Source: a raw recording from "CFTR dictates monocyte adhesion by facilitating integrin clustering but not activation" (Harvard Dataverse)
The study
The authors ask what part the chloride channel CFTR, mutated in cystic fibrosis, plays in monocyte adhesion through integrins. The flow-chamber collection covers three experiment days, with or without the chemokine CCL2 and with 0, 10 or 50 µM CFTR inhibitor, so that cell behaviour under flow can be compared between conditions.

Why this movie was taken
It is one field (Adherence field 3, 8 September 2022) of the condition with CCL2 and no inhibitor. The monocytes' source is not recorded for this assay; other folders use human blood monocytes. The paper describes a chamber coated with P-selectin and ICAM-1. The image is transmitted light with DIC-like relief; nothing is fluorescent and integrins are not labelled. Dark bands at top or bottom appear to be channel walls. Flow runs right to left (inferred from motion). 512 x 512 px, about 0.97 µm per pixel (inferred); 30 raw frames, 0.1 s apart (inferred), 0 to 2.9 s, with fixed contrast and no registration. No addition during the movie is recorded; shear stress and time since perfusion began are unknown. 'Adherence' names the assay, not each cell's behaviour. Cell density differs between fields, and so short a clip limits judging slow motion or lasting attachment.

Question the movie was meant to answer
Under flow with CCL2 and no CFTR inhibitor, which monocytes move, which stay in place, and does this change during the clip?

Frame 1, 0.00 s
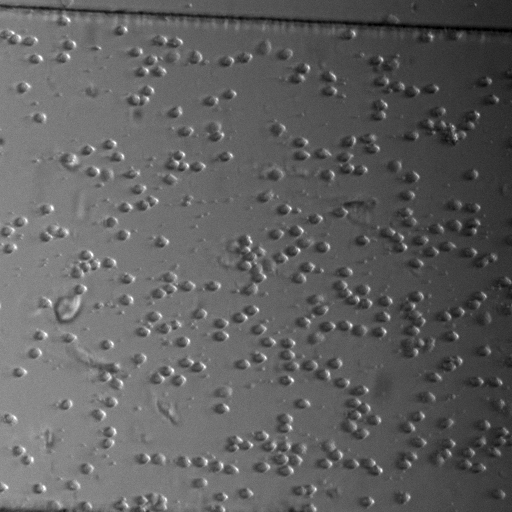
Monocytes sit in a flow chamber that stands in for an inflamed vessel wall, reportedly coated with P-selectin and ICAM-1. In leukocyte recruitment generally, PSGL-1 on the monocyte forms short-lived bonds with P-selectin, so the cell tethers and rolls. CCL2 then acts through CCR2, a Gi-coupled receptor, to drive inside-out signalling that does two things to β2 integrins such as LFA-1: it activates them (talin-dependent) and gathers them into clusters, so that together they grip ICAM-1 against shear. Related work reports that CFTR-deficient monocytes fail at clustering rather than activation (PMC13685610), which is the step this study probes. Here CCL2 is present and CFTR is not inhibited, so the clip shows the reference behaviour: which cells hold and which are carried along.

At the start, a few hundred monocytes already populate the chamber, mostly about 10 µm across, singly or in short strings and small clusters. Most are round and sharply focused in one plane, as expected for cells at or near the coated floor, and few look flattened, so spreading is not evident. Some blurred cells probably lie above that plane, although motion during exposure could also soften them. The strings could reflect cells captured beside earlier arrivals, or simple crowding. One frame cannot separate arrested from rolling or merely settled cells; displacement must decide that.

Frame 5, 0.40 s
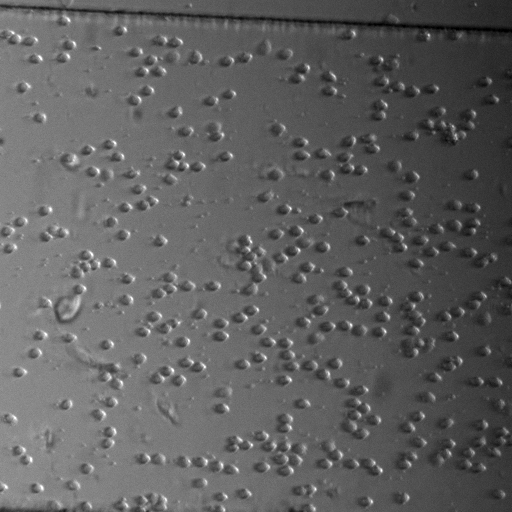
Most monocytes hold against the flow while a minority creep downstream, so this population mixes stationary and slowly moving cells. Over 0.4 s most singles, strings and clusters keep their positions. About ten of more than 300 tracked cells, often singles, advance 1-3 µm with the flow, roughly 3-8 µm/s on average. This is slow enough to suggest rolling on P-selectin, where bonds at the rear break as new ones form at the front, although rotation and the bonds themselves are not visible here. The cells that hold are probably gripped by β2 integrins on ICAM-1, but a pause or very slow rolling would look the same over so short a time.

One monocyte in a group of three near the upper wall is lost between 0.1 and 0.2 s, while its two neighbours stay. It probably detached, or was only passing by, and was swept away too fast to trace. Touching a group therefore does not guarantee retention.

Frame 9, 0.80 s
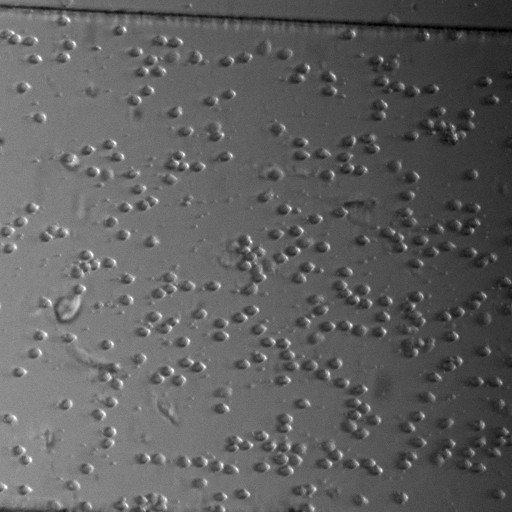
Monocyte movement under flow now looks stop-and-go: a few cells hold, slip downstream by about one cell diameter and are held again. A lone cell near the downstream end barely moves until 0.5 s, when it softens, then advances roughly 9 µm by 0.6 s (about 90 µm/s over that step) before returning to a slow creep. A single cell near the lower wall slips about 6 µm in the same step. A second single, further upstream, stays nearly fixed until 0.7 s, then shifts about 7 µm by 0.8 s. At that moment a grouped monocyte below mid-chamber, fixed until then, also blurs and moves about 6-7 µm away from its neighbours, which stay.

Such jumps fit failure of the load-bearing P-selectin–PSGL-1 bonds, with the cell swept along until new bonds catch it. In neutrophils rolling on P-selectin, breaking a single membrane tether produces just such a forward microjump (PMC4928115). Brief failure of weak integrin contacts could look the same. An average creep of 3-8 µm/s can therefore hide pauses and jumps, and a cell still for 0.3 s is not necessarily arrested.

Most monocytes, including nearly all those in strings and clusters, still hold, consistent with firm integrin–ICAM-1 adhesion but not proof of it.

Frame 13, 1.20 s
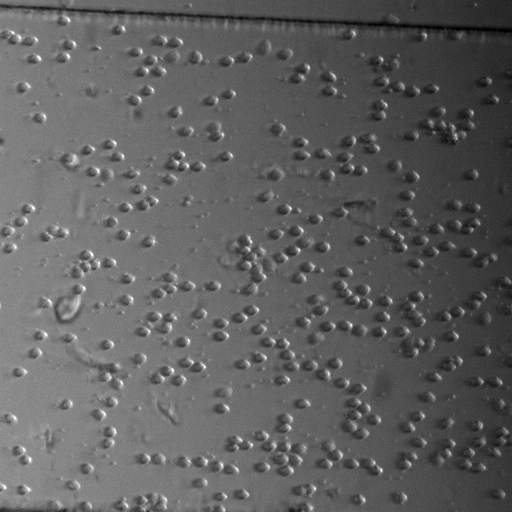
Most monocytes keep holding, while the small moving minority creeps downstream. A single cell at the downstream end, near the two other cells it trails beside, advances about 4 µm (roughly 10 µm/s). Another single, further upstream, covers 2-3 µm, mostly in the first 0.1 s, and then nearly stops. Several singles near both walls drift 1-2 µm. These movements fit slow rolling with pauses, probably because P-selectin bonds keep reforming before the cell is swept away. I see no new cell-diameter slip like those up to 0.8 s, but 0.4 s is too short to call this a shift toward firmer adhesion.

The monocyte that blurred at 0.8 s as it left its group is sharp again by 0.9 s, just upstream of a short string, and creeps only about 3 µm more by 1.2 s. It has been held again within about a cell diameter of where it let go, so this is a slip and recapture by the surface rather than a cell newly arriving from the flow.

Clustered cells are not all rigidly fixed: one member of a small group in the lower half of the chamber moves about 4 µm, partly across the flow, around a neighbour that stays. It may be pivoting on a local attachment or against that neighbour.

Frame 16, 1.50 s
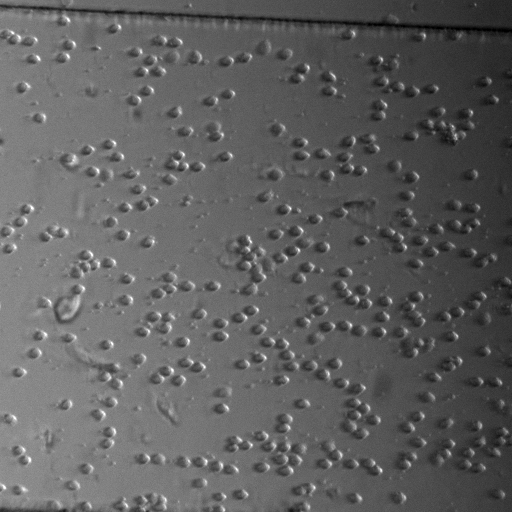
Retention still dominates: strings, clusters and most single monocytes, including nearly all those mid-chamber, stay fixed for another 0.3 s. The holding cells remain round, so their resistance to flow does not depend on obvious spreading; it fits β2 integrins gripping ICAM-1, although the bonds are not visible.

The clearest movers are a few singles near the two side walls. One near the upper wall and two near the lower wall each advance about 3-4 µm downstream, roughly 10-13 µm/s on average. Half or more of that distance comes in a single 0.1 s step of 2-3 µm, while the cell barely moves in between, and a few others shift 1-3 µm. This halting advance fits rolling on P-selectin, with one load-bearing bond giving way at a time. Shear is usually lower beside the side walls of such a chamber, so stronger drag is unlikely to explain movement there. Patchier coating or cells not yet arrested are possible, but this sample is small.

I see no clear detachment, capture or cell-diameter slip, so the balance between holding and creeping has not visibly changed.

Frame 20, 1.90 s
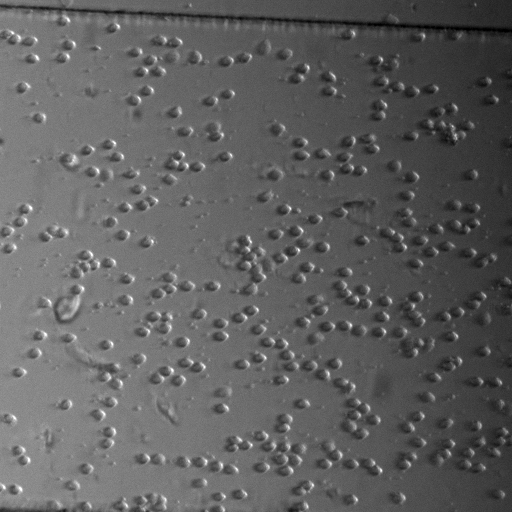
Two monocytes in groups let go, slip downstream and stop beside a neighbour, so stillness within a group did not mean permanent arrest. The end cell of a string below mid-chamber holds through 1.7 s, blurs at 1.8 s and is about 8 µm downstream at 1.9 s, against the next cell. In the upstream cluster toward the upper wall, another cell softens and shifts about 3 µm at 1.7 s, moves about 10 µm more by 1.8 s (roughly 100 µm/s) and is sharp again against its neighbour at 1.9 s, about 15 µm along in all.

Such abrupt release probably means the few load-bearing P-selectin or weak integrin bonds failed together. Where both stopped suggests the neighbour blocked or caught them; in other leukocytes, L-selectin binding PSGL-1 supports such cell-cell capture, though new floor bonds would also explain it.

At 1.8 s a monocyte or other particle crosses the upper part of the chamber as a faint streak at least 300 µm long within one exposure, so unattached material travels at millimetres per second. Against that stream, even the 100 µm/s slips are strongly braked by the surface.

A few singles, mainly near the lower wall, creep up to 4 µm (about 10 µm/s), consistent with slow rolling. Most others hold.

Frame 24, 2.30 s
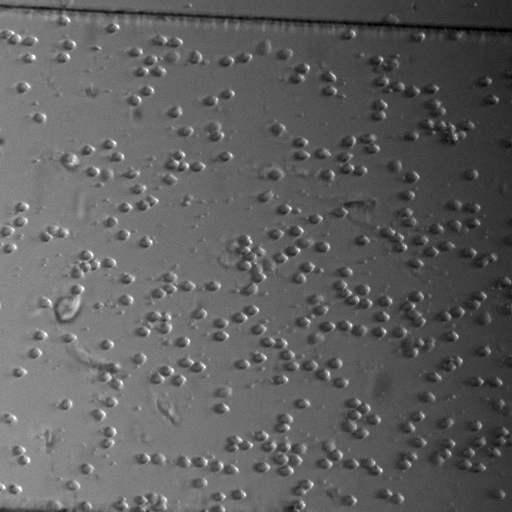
Grouped monocytes that let go can now be seen leaving in the stream. The end cell of the string below mid-chamber, which had stopped against its neighbour by 1.9 s, is gone by 2.1 s while that neighbour stays, and a faint streak more than 200 µm long runs downstream from its place. Near the upstream end, a small cell wedged between two larger ones holds through 2.2 s, fades at 2.3 s and leaves a similar streak. Once their last bonds failed, these cells went from nearly still to millimetres per second, the speed of unattached cells, with no rolling phase visible.

In the upstream cluster toward the upper wall, the cell that slipped earlier holds through 2.1 s, blurs at 2.2 s and ends about 15 µm away, beyond its neighbour (roughly 75 µm/s). It skirts that neighbour, so the pause may have been a physical block or a brief cell-cell bond rather than integrin arrest.

Near the lower wall, a monocyte arrives blurred beside a single cell at 2.2 s and is sharp just downstream of it at 2.3 s. A cell in the free stream would be smeared, so something is slowing it, possibly P-selectin bonds or contact with its neighbour.

A few singles creep 2-4 µm (about 5-10 µm/s), consistent with slow rolling. Most monocytes still hold, so turnover is confined to a few cells while the stationary majority persists, probably through integrin–ICAM-1 bonds.

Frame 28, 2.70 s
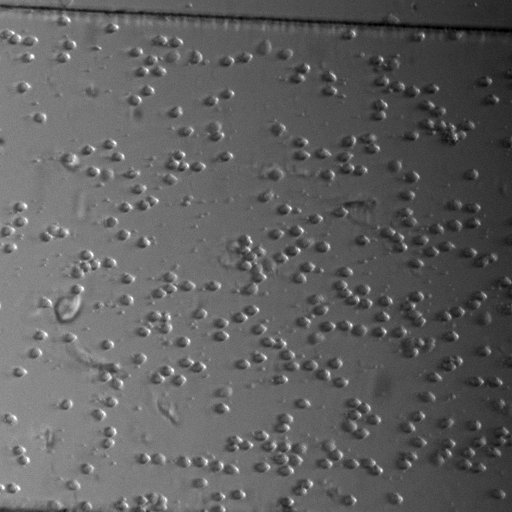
The monocyte that was sharp near the lower wall at 2.3 s is gone by 2.4 s, while the single cell just upstream of it stays and creeps only 1-2 µm. It was therefore slowed for only 0.1-0.2 s, which fits a transient tether or a glancing contact with its neighbour, and firm integrin arrest is ruled out for that cell. Contact with the surface alone does not secure a monocyte; enough bonds must form before the first ones break.

Stop-and-go movement continues in a few cells. In the upstream cluster toward the upper wall, one monocyte separates from its neighbour and shifts roughly 6 µm downstream while the neighbour stays. Another near the lower wall ends about 11 µm along, most of it in two steps between 2.4 and 2.6 s, and scattered singles creep 2-3 µm. Rolling on P-selectin with occasional bond failure probably explains these movements, though weak integrin contacts could also yield. Faint streaks a few hundred micrometres long still cross the chamber, so the stream has not stopped and the held cells are resisting it.

Most strings, clusters and singles still hold, consistent with β2 integrin–ICAM-1 adhesion, so instability remains confined to a small minority.

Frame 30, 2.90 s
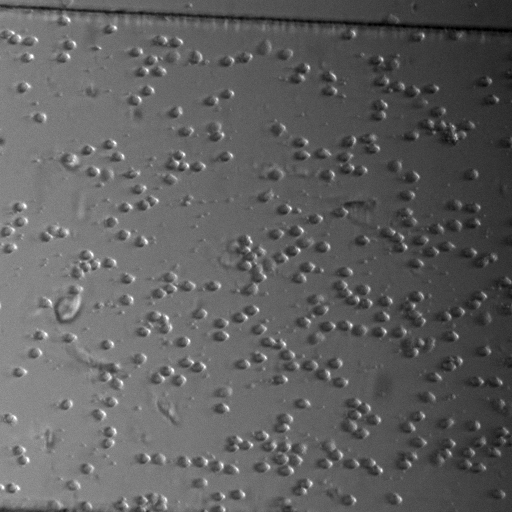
The monocyte population ends the clip as it began, with a large stationary majority and a few cells that keep slipping. In the upstream cluster toward the upper wall, the cell that separated before 2.7 s moves another 5 µm downstream by 2.8 s (about 50 µm/s). At 2.9 s it has faded to a ghost with a faint streak about 60 µm long running downstream of it, while its neighbour stays: its last bonds have probably failed during that exposure and the stream is taking it. A monocyte close to the lower wall also blurs at 2.9 s, but the clip ends before its release can be confirmed.

A single cell toward the downstream end is fixed from 2.3 to 2.8 s, then steps just over 1 µm, and a few others creep 1-2 µm, consistent with stop-and-go rolling.

Most strings, clusters and singles have held for nearly 3 s, probably through β2 integrin–ICAM-1 bonds. Because some grouped cells let go after long pauses, this supports adhesion without proving lasting arrest. Any contribution from CCL2 or CFTR needs the other conditions.

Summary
Monocytes divide between a held majority and a small slipping minority. In leukocytes generally, brief P-selectin–PSGL-1 bonds permit rolling, while chemokine signalling through CCR2 activates and clusters integrins to grip ICAM-1. None of these molecules is visible here.

Of about 330 tracked cells, roughly 80% move less than 1 µm from 0 to 2.9 s and about 7% move 3 µm or more. The holding cells remain round, so holding needs no obvious spreading. A few singles creep downstream with pauses and jumps, probably rolling: one at the downstream end and one near the lower wall each cover about 26 µm.

Grouped cells can also let go. One leaves a trio by 0.2 s. Another leaves a string by 2.1 s after slipping and pausing, and a third leaves a tight group at 2.3 s; both depart as streaks, at millimetres per second. In the upstream cluster, a single cell slips repeatedly after 1.6 s, travels about 40 µm, and is streaking away at 2.9 s. A cell that slipped from its group at 0.8 s is sharp again by 0.9 s, upstream of a string, and then only creeps.

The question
The movie answers this partly. It clearly shows who moves: most monocytes keep their positions throughout, while scattered singles, several near the side walls, creep downstream. Behaviour changes in only a few cells, which slip, are held again or are lost. The overall balance does not visibly shift. Streaks from 1.8 s on show that the stream is fast, so the held and creeping cells are braked by the surface.

Three seconds cannot separate firm arrest from long pauses, and shear is unknown. No lasting capture from flow was seen. In same-day fields, about 6-7% of cells move 3 µm or more downstream with CCL2 (three fields), against about 25% and 40% in two sparser fields without it. This fits CCL2 promoting holding, but it is one day and few fields. One field with CCL2 and 10 µM CFTR inhibitor also has about 6% movers but fewer cells, too little to judge CFTR.

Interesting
1. Some rollers slow down. The downstream single covers about 15 µm by 0.8 s, then 5, 5 and 2 µm over the next intervals; the lower-wall single slows similarly. Much of the early distance comes from one or two jumps, and the creep between jumps stays near 2 µm/s across the movers, so fewer slips, rather than slower rolling, explains most of it. Bonds may be accumulating, but a few chance jumps would look the same. Confidence: moderate for fewer large slips in these cells, low for cause. Test: longer tracking with tracer beads, with and without β2 or CCR2 blockade.

2. Slipping cells often stop beside neighbours. This could be secondary capture through L-selectin–PSGL-1, or simple obstruction and chance in a crowded field. Confidence: low to moderate. Test: compare stopping sites with randomised positions, vary density, and block L-selectin or PSGL-1.

3. The same few cells supply much of the movement while nearby cells hold, and their steps are not synchronised, which argues against a shared flow pulse. Monocytes may differ in subset, CCR2 level or integrin activation, or the coating may be patchy. Confidence: high for the difference, low for cause. Test: live CD14/CD16 labelling and an integrin-activation reporter, with the coating mapped.

